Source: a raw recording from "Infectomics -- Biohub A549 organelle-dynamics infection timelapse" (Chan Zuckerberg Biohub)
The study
Live human A549 lung adenocarcinoma cells carrying fluorescent reporters are filmed on Mantis, a combined label-free and light-sheet microscope. With this marker, the archive holds 45 fields given dengue virus (MOI 5; five wells) and 9 uninfected control fields (one well).

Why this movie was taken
It is one dengue field from that collection, made to record organelle dynamics during infection; it was not chosen for what it shows and may be uneventful. Left panel: fluorescence, green = SEC61B (endoplasmic reticulum), magenta = pAL40 (viral infection reporter). The record does not explain pAL40; from general knowledge, flavivirus sensors of this kind are anchored in the ER and move into the nucleus once the viral protease cuts them. Right panel: label-free phase of the same field, one plane. 67 frames, 30 min apart, from 3 to 36 h after infection (taking the archive's 'hours post perturbation' as the first frame); virus addition is not filmed. 0.227 µm per pixel. Fluorescence is a projection that may miss part of the cells' depth, shown with gamma 0.7 and fixed contrast; the brightest parts can saturate. Bleaching, drift and focus are uncorrected. Fields of one well may overlap.

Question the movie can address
Do the ER marker, the infection reporter, and the cells' shape and number change over this period, and if so when and in which cells?

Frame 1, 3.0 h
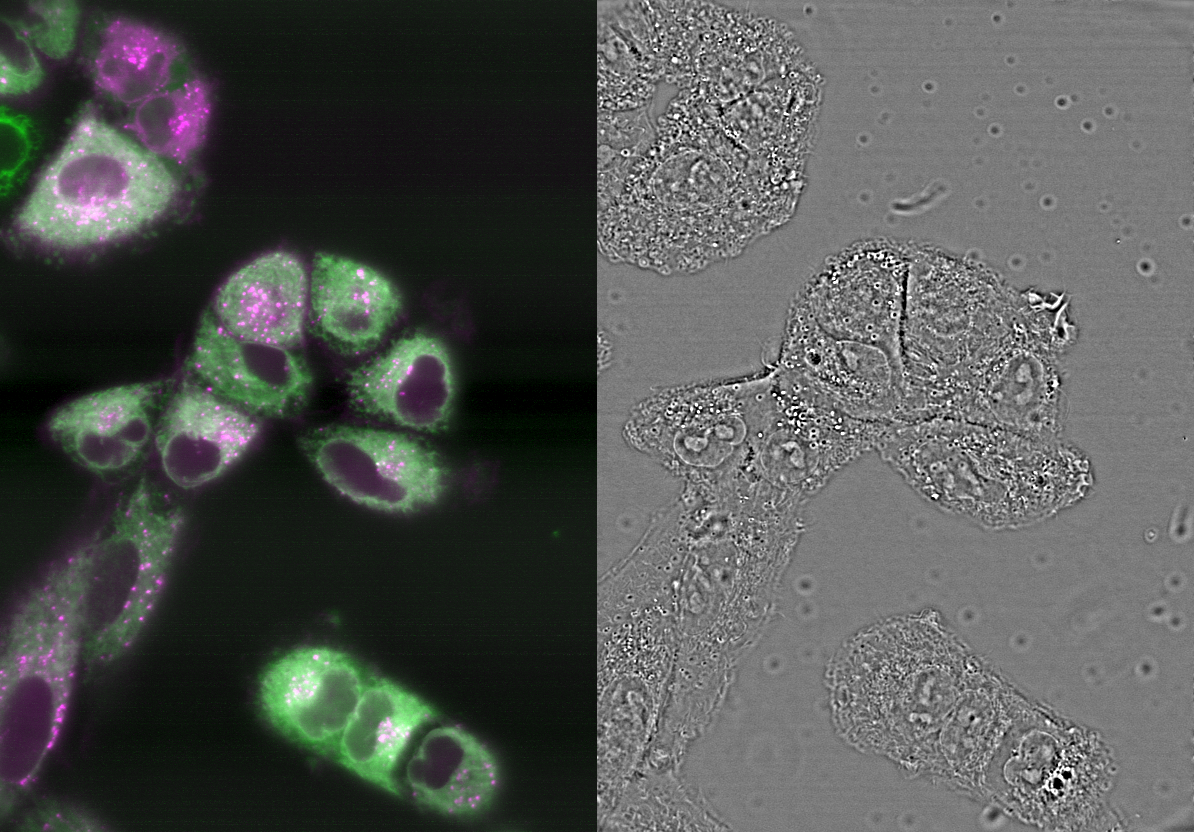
These A549 cells, which come from lung epithelium, carry two reporters of the compartment dengue virus depends on. SEC61B belongs to the translocon, the channel that feeds new proteins into the ER, so it marks the ER network and the nuclear envelope continuous with it. From other work, dengue enters through endosomes, its RNA is translated at the ER, and the viral protease NS2B-NS3 then cuts the polyprotein while ER membrane is remodelled into replication sites. If pAL40 is an ER-anchored protease sensor, cutting should release its signal into nuclei.

At 3 h the cells look healthy and uncommitted: they lie spread in small islands with close contacts, and phase shows intact nuclei with distinct nucleoli. SEC61B fills the cytoplasm as a fine mesh and rings most nuclei, with no obvious ER collapse. Most nuclei exclude pAL40, which sits diffusely in the cytoplasm and in bright puncta, often clustered beside the nucleus; these are probably lysosomes or reporter aggregates, not proof of infection. Reporter levels vary between cells: two neighbours in the upper island are rich in pAL40 but poor in SEC61B. The large cell below them has some signal over its nucleus, but in a projection this could come from cytoplasm above or below, so each cell must be judged against its own start.

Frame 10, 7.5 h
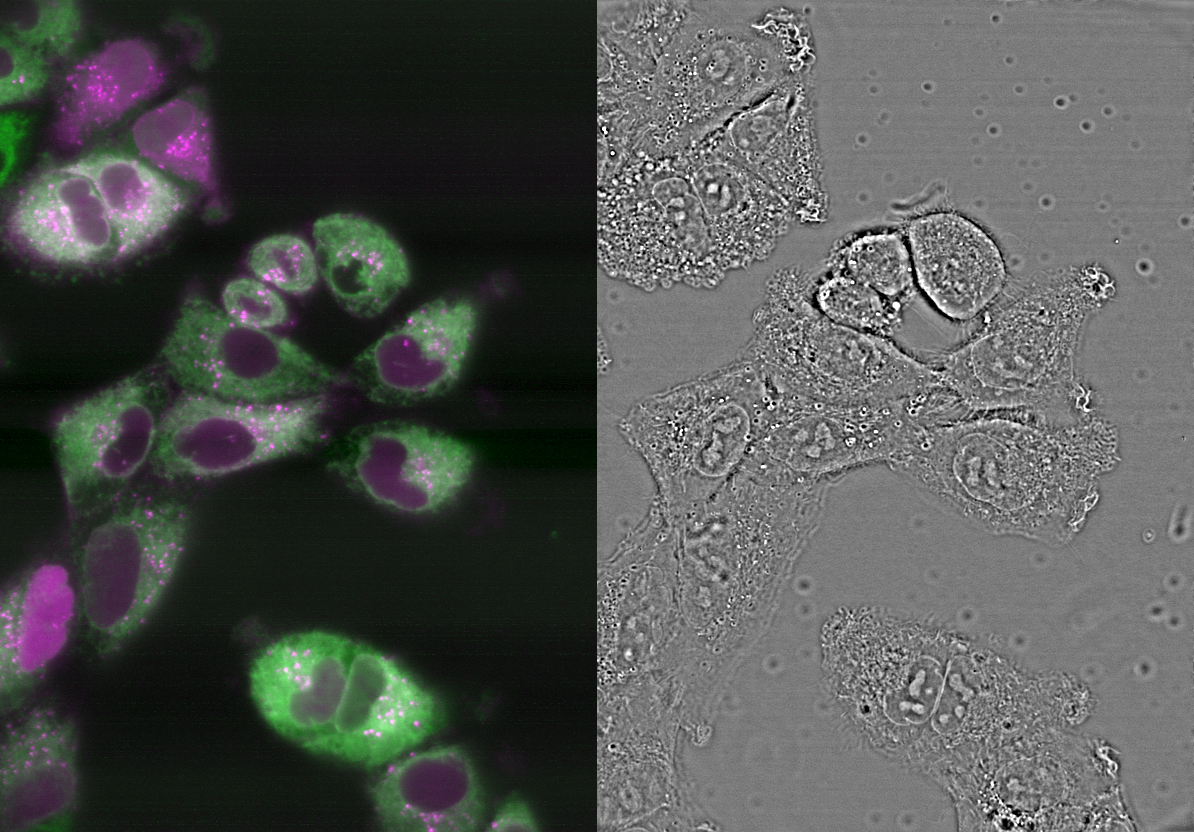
One cell now gives the first convincing sign of viral protease activity. In the elongated cell at the lower left edge, the nucleus excluded pAL40 at 3 h, begins to fill by 4.5-5 h, and has risen nearly fourfold by 7.5 h to match or exceed its cytoplasm. The cell pulls in at 3.5-4 h with retraction fibres and respreads by 4.5 h, but it still shows one nucleus and goes on filling for hours while spread, so nuclear envelope breakdown is an unlikely cause; NS2B-NS3 probably cut the ER anchor and freed the reporter for import. This is early for dengue, and one cell alone cannot rule out cleavage by host enzymes. The two pAL40-rich upper cells also gain some nuclear signal, more weakly and against a bright cytoplasm.

Elsewhere the cell cycle continues. The large upper cell rounded at 4 h, split by 4.5 h and its daughters respread, each with SEC61B re-ringing its nucleus. The top cell of the middle island rounded at 7 h and is now two small daughters; its neighbour is rounding, probably entering mitosis. Most other nuclei still exclude pAL40, and their ER keeps its mesh.

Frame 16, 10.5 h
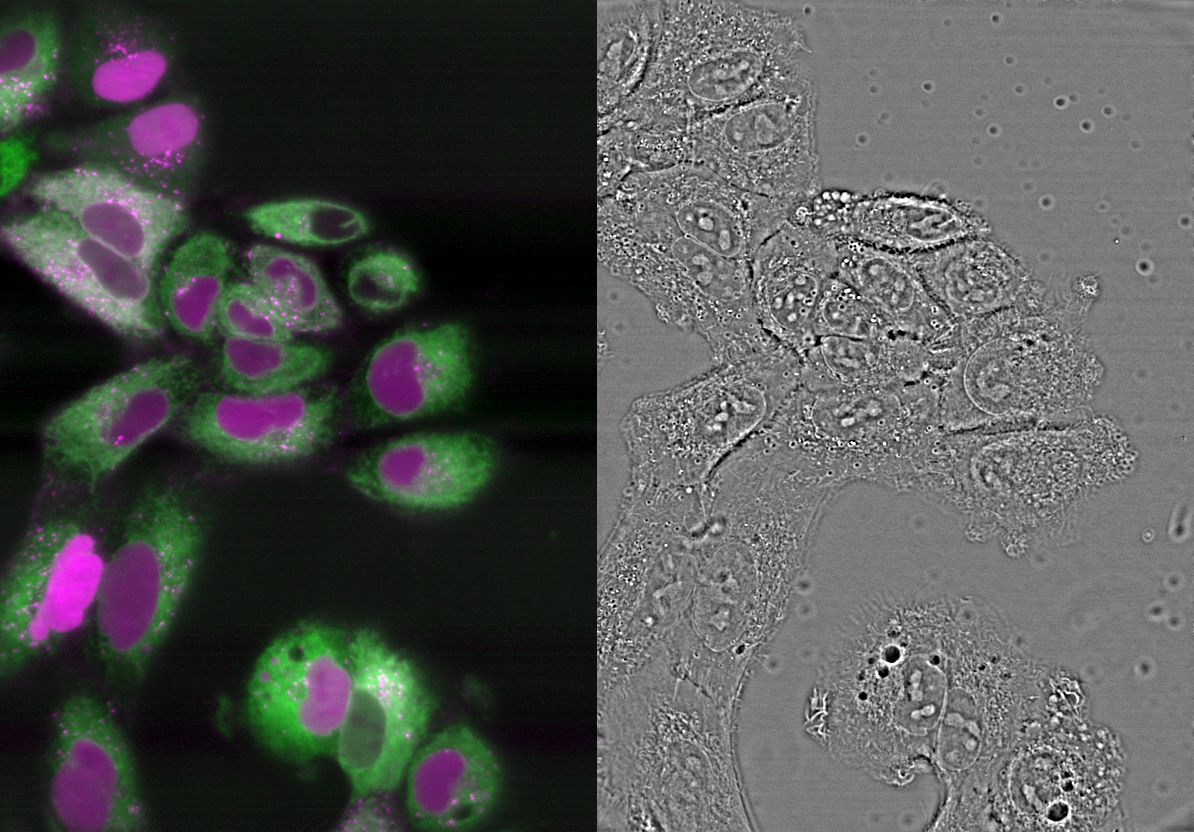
Protease sensor activation now spreads from one cell to much of the field. In the two upper pAL40-rich cells, signal leaves the cytoplasm as the nuclei brighten, most clearly from about 9 h; this redistribution fits cutting and nuclear import better than a simple rise in expression. Several middle-island nuclei fill more gradually. At MOI 5 many cells could be infected at similar times, and in two uninfected fields of this experiment nuclei still exclude pAL40 at this age, so spontaneous host cleavage is unlikely and the NS2B-NS3 reading gains strength.

Mitosis alone does not explain the shift. The rounding neighbour divided by 8 h, yet its daughters' nuclei remain dark, while some filling nuclei belong to cells that never rounded. Another middle cell rounded at 8 h and divided by 8.5 h; both its daughters then gained nuclear pAL40. In the paired lower cells, one nucleus roughly doubles in pAL40 while the other is unchanged.

The ER mesh and nuclear rims persist. Large phase-dark vacuoles grow in two lower cells, excluding SEC61B in one; the lower right cell already carried some at 3 h, so they need not follow infection. They could be macropinosomes, since cell edges there ruffle.

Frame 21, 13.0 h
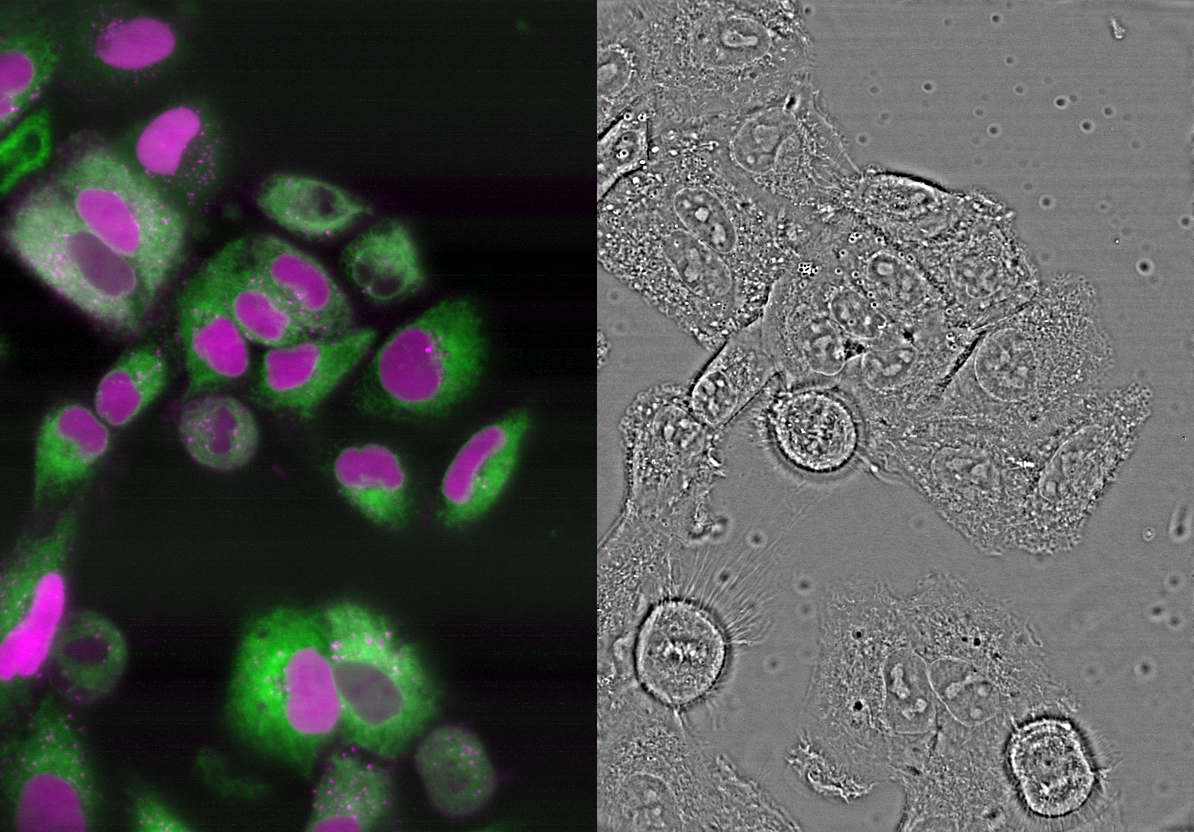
Cells whose sensor is already active keep dividing, and their divisions test what nuclear pAL40 means. The right-hand cell of the middle island, its nucleus already filled, rounds at 11 h and is two daughters by 11.5 h; a left-hand cell does the same at 12-12.5 h. As each enters mitosis, pAL40 spreads through the cell, then concentrates in both daughter nuclei within about 30 min. This fits an already cleaved, soluble reporter being re-imported, rather than fresh cutting. Three more positive cells are round at 13 h; one shows a metaphase-like plate and none blebs, so mitosis is likelier than death.

Activation still varies. Of the large upper cell's two daughters, one nucleus brightens from about 11.5 h while its sister lags, perhaps because they inherited unequal amounts of viral RNA or protease. The two daughters on the island's outer edge, born at 8 h, still exclude pAL40.

Nuclear shape also changes. The 11.5 h daughters have lobed or sausage-shaped nuclei by 12-12.5 h, with SEC61B crowded to one side. Their mother's nucleus was already notched beside its perinuclear ER and pAL40 puncta at 7.5-9 h, before its sensor clearly switched on, so a notch by itself need not report infection. ER elsewhere keeps its mesh.

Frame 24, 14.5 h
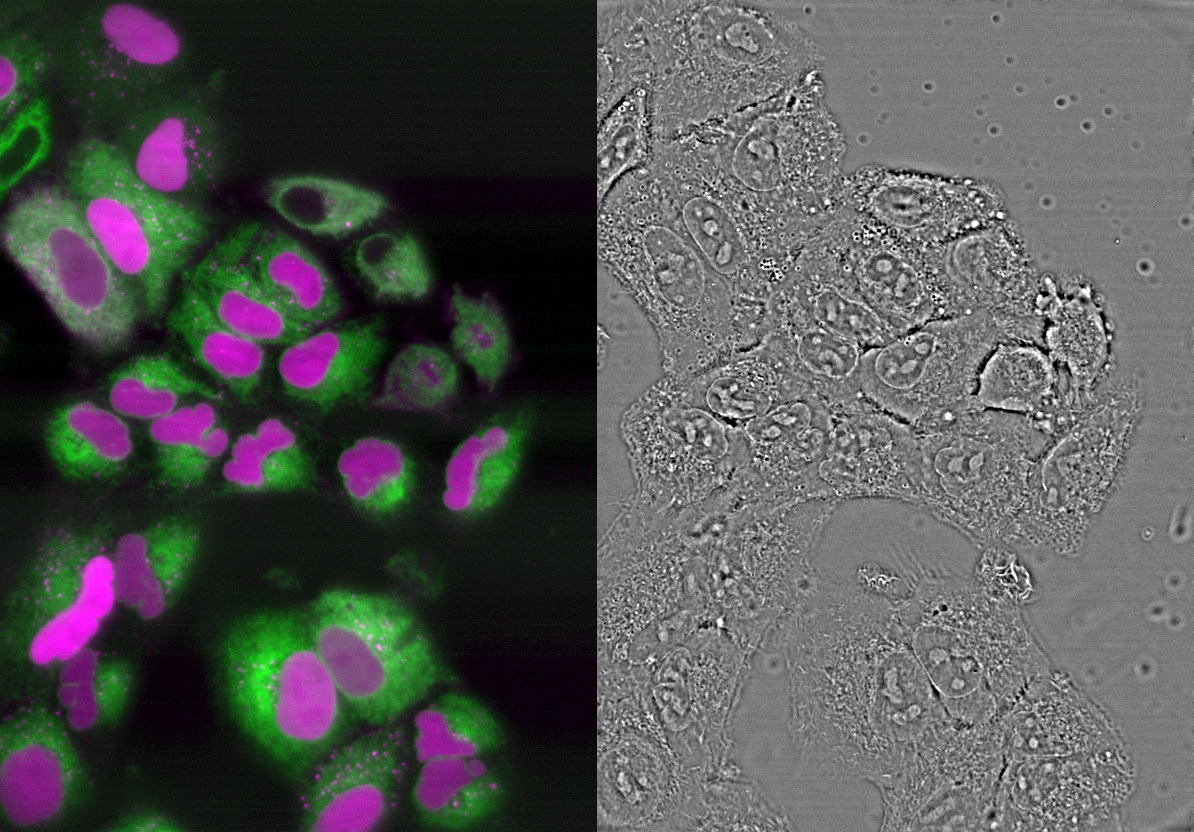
All three cells that were round at 13 h divide by 13.5 h, confirming mitosis rather than death, and pAL40 is already concentrated in their daughters' nuclei. The large cell at the island's outer right follows: its nuclear pAL40 disperses as it rounds at 14 h, and by 14.5 h it is two blebbing, still-compact daughters just beginning to regain nuclear signal. Sensor-positive cells therefore still complete division.

Nuclear deformation, first seen in the 11.5 h daughters, now becomes common. The 13.5 h daughters start with fairly smooth nuclei that become bent or lobed over the next hour, and several have a compact SEC61B mass in the concavity; the slightly older pair to the left stays mostly smooth. Uninfected cells of this experiment can also show strongly lobed nuclei, and nuclei notched beside bright ER, so lobing alone is not a sign of infection. What separates this field is the ER itself: SEC61B is becoming more clumped than at 6-9 h, whereas it is not in the uninfected fields, so virus-driven crowding of ER is plausible.

In the large upper cell's brighter daughter, pAL40 leaves the cytoplasm as the nucleus gains it, supporting sensor cleavage; its sister lags. The two outer-edge daughters born at 8 h still exclude it.

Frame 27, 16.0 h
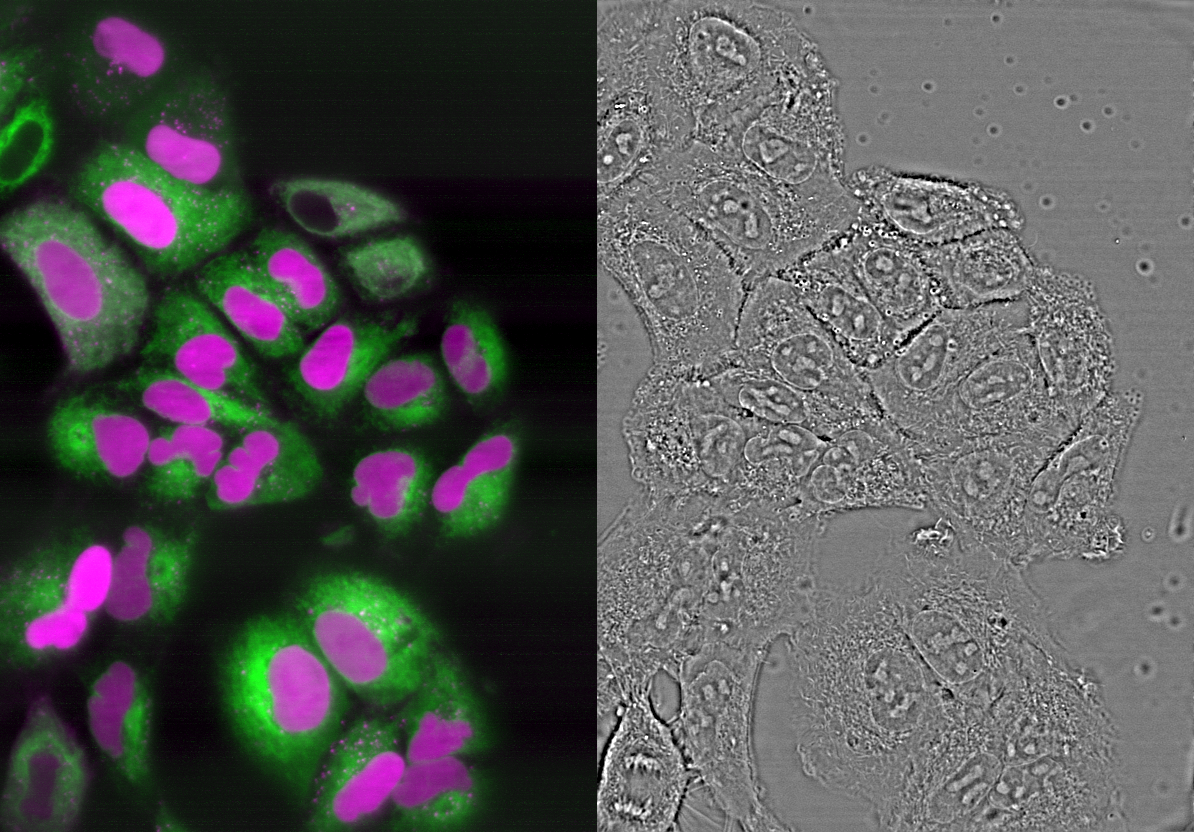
The late responders are catching up. In the large upper cell, the lagging daughter's nucleus gains pAL40 steadily and now outshines its cytoplasm, and the dimmer nucleus of the paired lower cells nears its neighbour's level. Neither cell divides here, so continuing sensor cleavage is the likeliest cause. The upper outer-edge daughter still excludes pAL40. Its sister's nuclear outline blurs from 15.5 h, but SEC61B also overlies it, so overlapping ER is as plausible as early import.

The pair that divided by 14.5 h refills its nuclei by 15 h and respreads, repeating the fast re-import. In the lower left corner, another positive cell has dispersed its nuclear pAL40 and shows two parallel chromatin bands in phase, consistent with anaphase.

Nuclear lobing proves changeable: one left-hand nucleus folds at 15 h and is smooth again by 15.5 h, while several others remain lobed. Beside it, SEC61B forms a compact ring around a dimmer centre, perhaps ER packed around the centrosome, though virus-remodelled membrane cannot be excluded.

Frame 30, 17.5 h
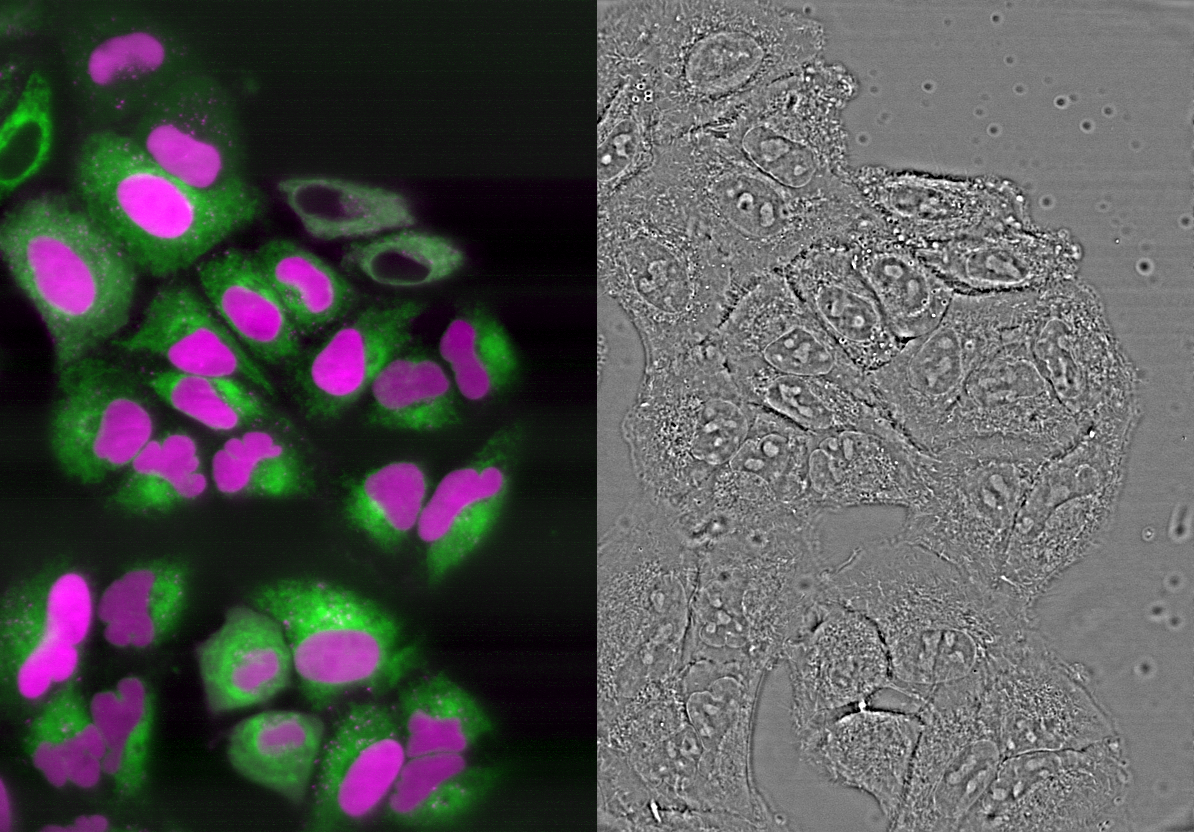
Two cells with enough pAL40 to judge still exclude it, and they now give a clear internal contrast. Both daughters on the island's outer edge have sharply dark nuclei ringed by SEC61B while pAL40 stays in their cytoplasm, as in the uninfected fields, so the blurred nucleus noted at 16 h was overlying ER, not early import. They are probably uninfected or have too little protease activity to cut the sensor, though host differences could also protect them. A third dark nucleus, in the SEC61B-rich cell at the upper left edge, is uninformative because that cell shows almost no pAL40. Meanwhile, the large upper cell's late daughter keeps shifting pAL40 from cytoplasm to nucleus without dividing, as continuing cleavage would predict.

Sensor-positive cells still divide. The left of the paired lower cells rounds by 17 h, its pAL40 dispersed and SEC61B wrapped around the chromosome region; by 17.5 h its two daughters are regaining nuclear pAL40. The corner cell in anaphase at 16 h also completes division, and lobed nuclei soon appear there, again linking lobing to mitotic exit. However, several older daughters remain lobed around dense ER, while the left-hand SEC61B ring loosens, so it was not a stable structure.

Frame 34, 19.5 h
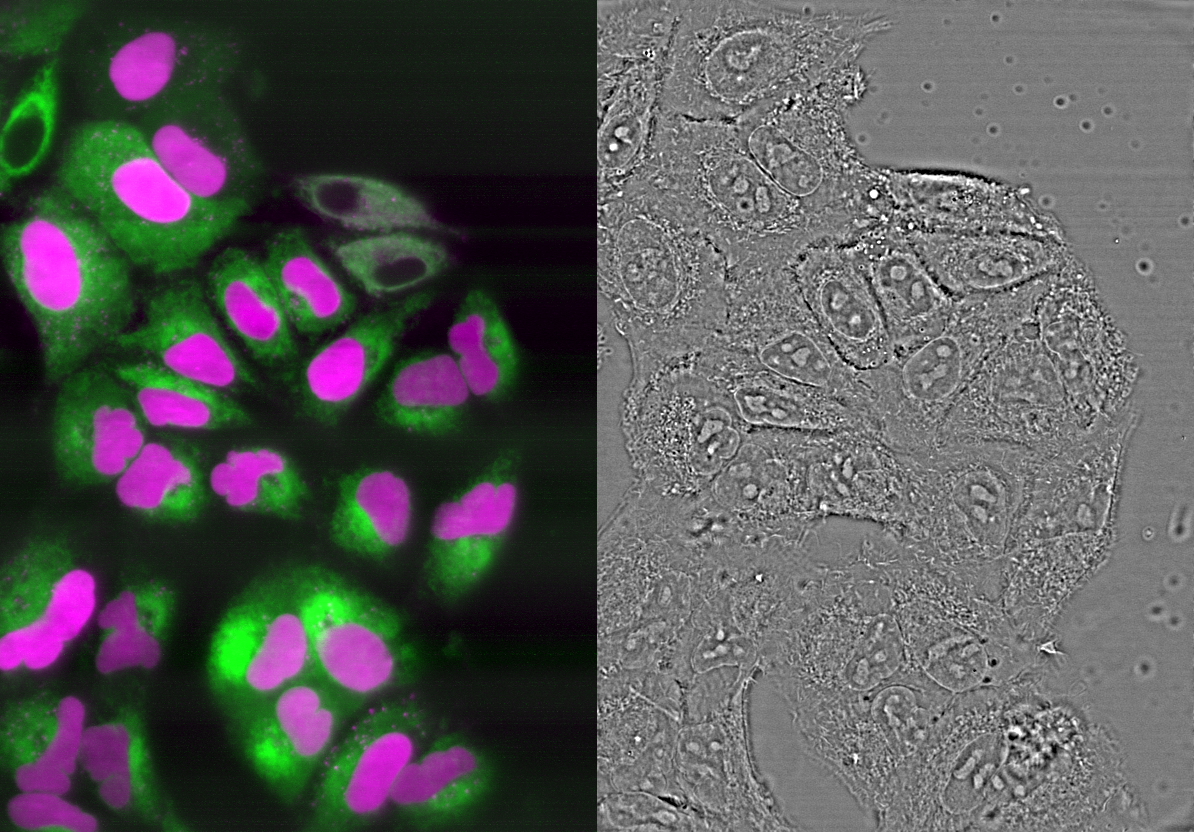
The first sensor-positive cell dies. In the lower right cluster, one of two closely apposed cells has an intact pAL40-filled nucleus at 18 h; by 18.5 h that nucleus is gone and phase shows a tight, granular, blebbed mass, with only faint reporter fragments. The corpse remains beside its neighbours, whose nuclei stay intact. This rapid collapse suggests apoptosis, perhaps triggered by infection, but one death cannot exclude other causes such as light damage.

The pair born at 17.5 h takes the opposite course: both daughters refill their nuclei by 18 h and respread. SEC61B then gathers beside their nuclei, and the lower nucleus indents by 19 h, so lobing again follows mitosis. ER also condenses in the undivided neighbour, so mitotic exit alone is not enough; virus-remodelled membrane is possible. Across the field SEC61B is now at its most clumped, as in dengue field B4, while two uninfected fields show no such rise.

Both outer-edge cells still exclude pAL40, and so does the SEC61B-rich cell at the upper left edge, though it has too little pAL40 to judge.

